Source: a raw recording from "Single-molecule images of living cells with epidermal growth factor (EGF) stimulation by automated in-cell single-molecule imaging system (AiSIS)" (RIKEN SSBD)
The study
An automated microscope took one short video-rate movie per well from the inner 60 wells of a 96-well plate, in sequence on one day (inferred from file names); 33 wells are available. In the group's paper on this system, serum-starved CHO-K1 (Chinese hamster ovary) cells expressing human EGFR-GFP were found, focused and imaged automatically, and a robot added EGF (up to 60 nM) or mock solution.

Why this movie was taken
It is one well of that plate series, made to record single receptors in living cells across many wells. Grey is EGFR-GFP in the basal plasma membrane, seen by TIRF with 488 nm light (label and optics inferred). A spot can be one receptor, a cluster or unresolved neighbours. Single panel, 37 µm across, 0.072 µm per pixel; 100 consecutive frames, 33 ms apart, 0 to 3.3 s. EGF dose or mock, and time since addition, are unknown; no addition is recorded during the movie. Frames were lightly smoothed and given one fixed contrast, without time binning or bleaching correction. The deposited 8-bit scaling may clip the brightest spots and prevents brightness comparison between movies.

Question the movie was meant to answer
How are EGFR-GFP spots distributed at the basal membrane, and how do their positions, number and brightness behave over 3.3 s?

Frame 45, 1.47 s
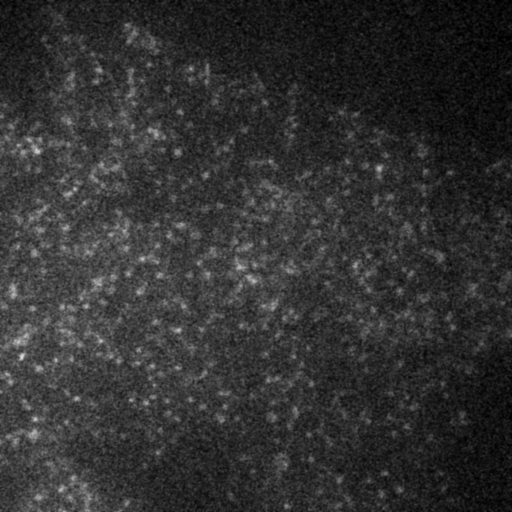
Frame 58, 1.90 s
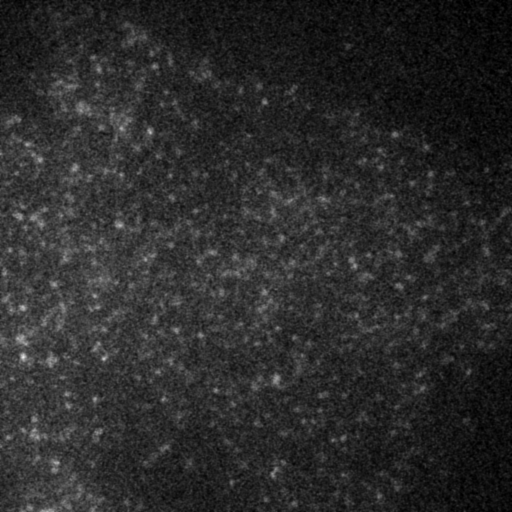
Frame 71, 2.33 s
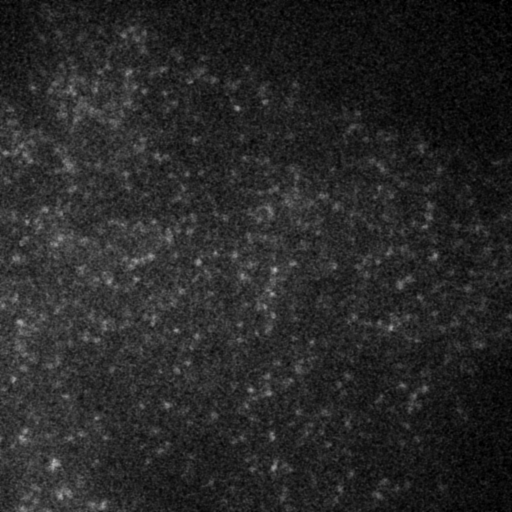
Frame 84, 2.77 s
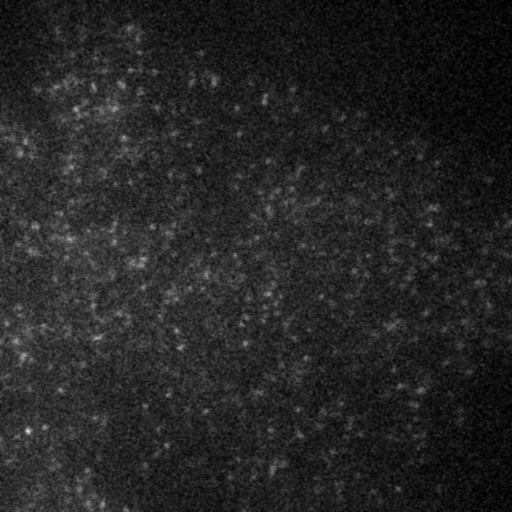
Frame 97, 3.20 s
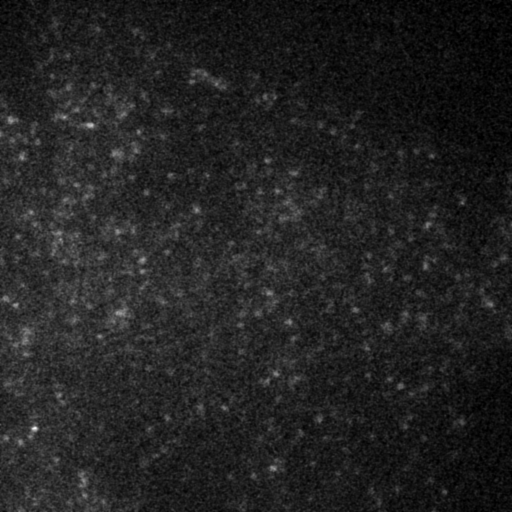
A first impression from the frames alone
One submicrometre EGFR site is occupied, emptied and reoccupied at least twice. Seen: a spot is prominent at 1.47 s, indistinct near 1.57 s, back at 1.77-2.07 s, dark at 2.30 s and back from about 2.40 to 2.83 s, each time within about 0.2 µm (positions from the notes). The patch above it stays enriched. Known: freely diffusing EGFR would leave such a site within tenths of a second, and GFP blinks. Inference: a fixed trap that keeps capturing new receptors would gate where receptors meet. An immobile GFP that goes dark and returns explains the same record. The later occupancies last about half a second or less, shorter than the site itself, which makes refilling attractive but does not prove it.

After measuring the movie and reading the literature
Flickering EGFR spot, not a site proven refilled
One small spot of EGF receptors near the cell's left side brightens and dims while wandering about a quarter of a micrometre, but in the two gaps described it never went fully dark for more than about one frame, so slow movement and flicker explain it without a fixed trap being refilled.

Tests that would settle refilling could not be run: a fixed-cell blinking control, a trap marker, sparse labelling and a second movie. The one available, returns after dark gaps, did not clearly support it.

Seen, at one site in one movie: a spot about 1 µm below a receptor-rich patch brightens above nearly all neighbouring positions in f39-45, f54-63, f72-87 and f95-97. Near 1.57 s the signal halves but remains; at 2.30 s only one frame is properly dark. Thus 0 of the 2 quoted gaps is a long emptying, and bridging three missed frames joins f28-87 into one track. The deepest gap, f88-94, falls outside the reader's window.

A single immobile blinking GFP is the reader's alternative, and the positions argue strongly against it: 0 of 400 injected fixed spots reached the observed 277-nm range. Two fixed blinkers about 0.25 µm apart are not excluded (13 of 200 match scatter and motion). A slow receptor in a fixed 350-nm region matches more often (34 of 200). The average confinement published for this system, 264 nm, with D 0.1 µm²/s rarely does (1 of 200), which counts against the simplest form of my reading. Brightness levels and an apparent splitting at f64-69 suggest more than one receptor (inference).

Across the movie, track restarts at one place are frequent (169 of 820 tracks), but many 'gaps' keep about two thirds of the signal. When the place is truly dark for at least 5 frames, returns are only 1.15-1.4 times those in a near control ring, P 0.06-0.34. After 3 dark frames, and in some wider-ring tests, returns do exceed controls. Blinking, uneven density and recapture could each give that, and one colour cannot separate them.

Could processing have produced it? The excerpt has no repeated frames and little drift. No frames were averaged over time. Light smoothing and my own filter merge neighbours closer than about 0.25 µm, and a fixed display contrast with falling brightness makes a dim spot look absent in still frames. That probably created the impression of full emptying. TIRF is a projection of a thin layer, so a receptor moving away from the glass would also dim; this is untested.

The nearest opened paper, PMC6076334, already describes slow, confined and oligomerised EGFR on this scale; PMC4648588 describes reversible immobilisation in clathrin-coated pits. Nothing new is established here. Untested: cause, EGF treatment, structure beneath, and whether any molecule was replaced. I give refilling 12%.

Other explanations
1. One immobile blinking GFP (the first reader's rival): about 1%. Injected into the real frames with the same windows, 0 of 200 at random places and 0 of 200 beside the patch reached the observed scatter or 277-nm range (medians 42 and 50 nm). The simulation assumes spot width, noise and amplitude.
2. Two immobile blinking GFPs about 0.25 µm apart: about 12%. Added on review and not excluded: 104 of 200 match the scatter and 13 of 200 match scatter and within-occupancy motion. Against: motion within occupancies is usually too small (24 of 200 reach the observed) and the slide at f28-34 is unexplained.
3. Fixed trap refilled by different receptors: about 12%. For: scatter and the apparent departure. Against: neither quoted gap is a long emptying; no clean incoming track was linked at f49 or f72; and movie-wide, after 5 or more dark frames, returns within 4.5 px are 14-27 of 186-239 against 12-19 in a near control ring (ratio 1.15-1.4, P 0.06-0.34; at 8 frames 1.2-1.3, P 0.14-0.21).
4. Chance passages in a crowded area: about 5%. The same near control shows that new tracks pass within 4.5 px of an emptied place about 7-9% of the time.
5. Drift, focus or repeated frames: under 1%.

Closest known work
Nearest: PMC6076334 (passages read): same construct and system, confinement and slow states within about 270 nm; does not follow individual sites in the passages read. What is left as new: nothing established; only the untested idea that one site is refilled.
PMC4648588 (passages read): EGFR alternates reversibly between free, confined and immobile states lasting about 0.5-1 s, and gathers in and escapes from clathrin-coated pits; clathrin is identified there, not here.
PMC11548882 (passages read): transient visits of EGFR to PI(4,5)P2 nanodomains in HeLa, shown with a second label.
PMC10170156 (passages read): confinement in tetraspanin nanodomains gates EGFR ligand binding, close to the 'gating' idea.
PMC7536177 (abstract only): blinking causes overcounting; other fluorophores.
PMC6650801 (abstract only): EGFR-eGFP mobility and aggregation in CHO cells by FCS and FRAP.

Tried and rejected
Corrections on review. My first draft said a single receptor in a fixed domain could not scatter this much; that held only for the published averages, and a 350-nm box with slow motion fits, so the claim that several molecules or a drifting region are required is withdrawn. I had also not tested two immobile blinkers; they are not excluded. I had added distance bins from a check, counting some ends twice: '25 of 222' is 22 of 221 when each end counts once (expected 13.5).
Against my reading: after only 3 dark frames returns do exceed the near control (23 of 187 against 12.7, P 0.006; looser cut 42 of 269 against 21.8), and one looser test with the wider ring and 5 dark frames does too (26 of 237 against 15.5, P 0.009); 8 dark frames at the looser cut gives 22 of 221 against 13.5 (P 0.02). These P values assume independent events, and twelve settings were run.
The eightfold excess of recurrent sites shrank with gap bridging, and 47 apparent returns within 1.5 px kept a median 0.66 of their signal in the gap (control 0.07). A diagonal line in the y kymograph is not the source of the f72 return: it reaches (19,349) at f74, after the site reappeared at (25,355).

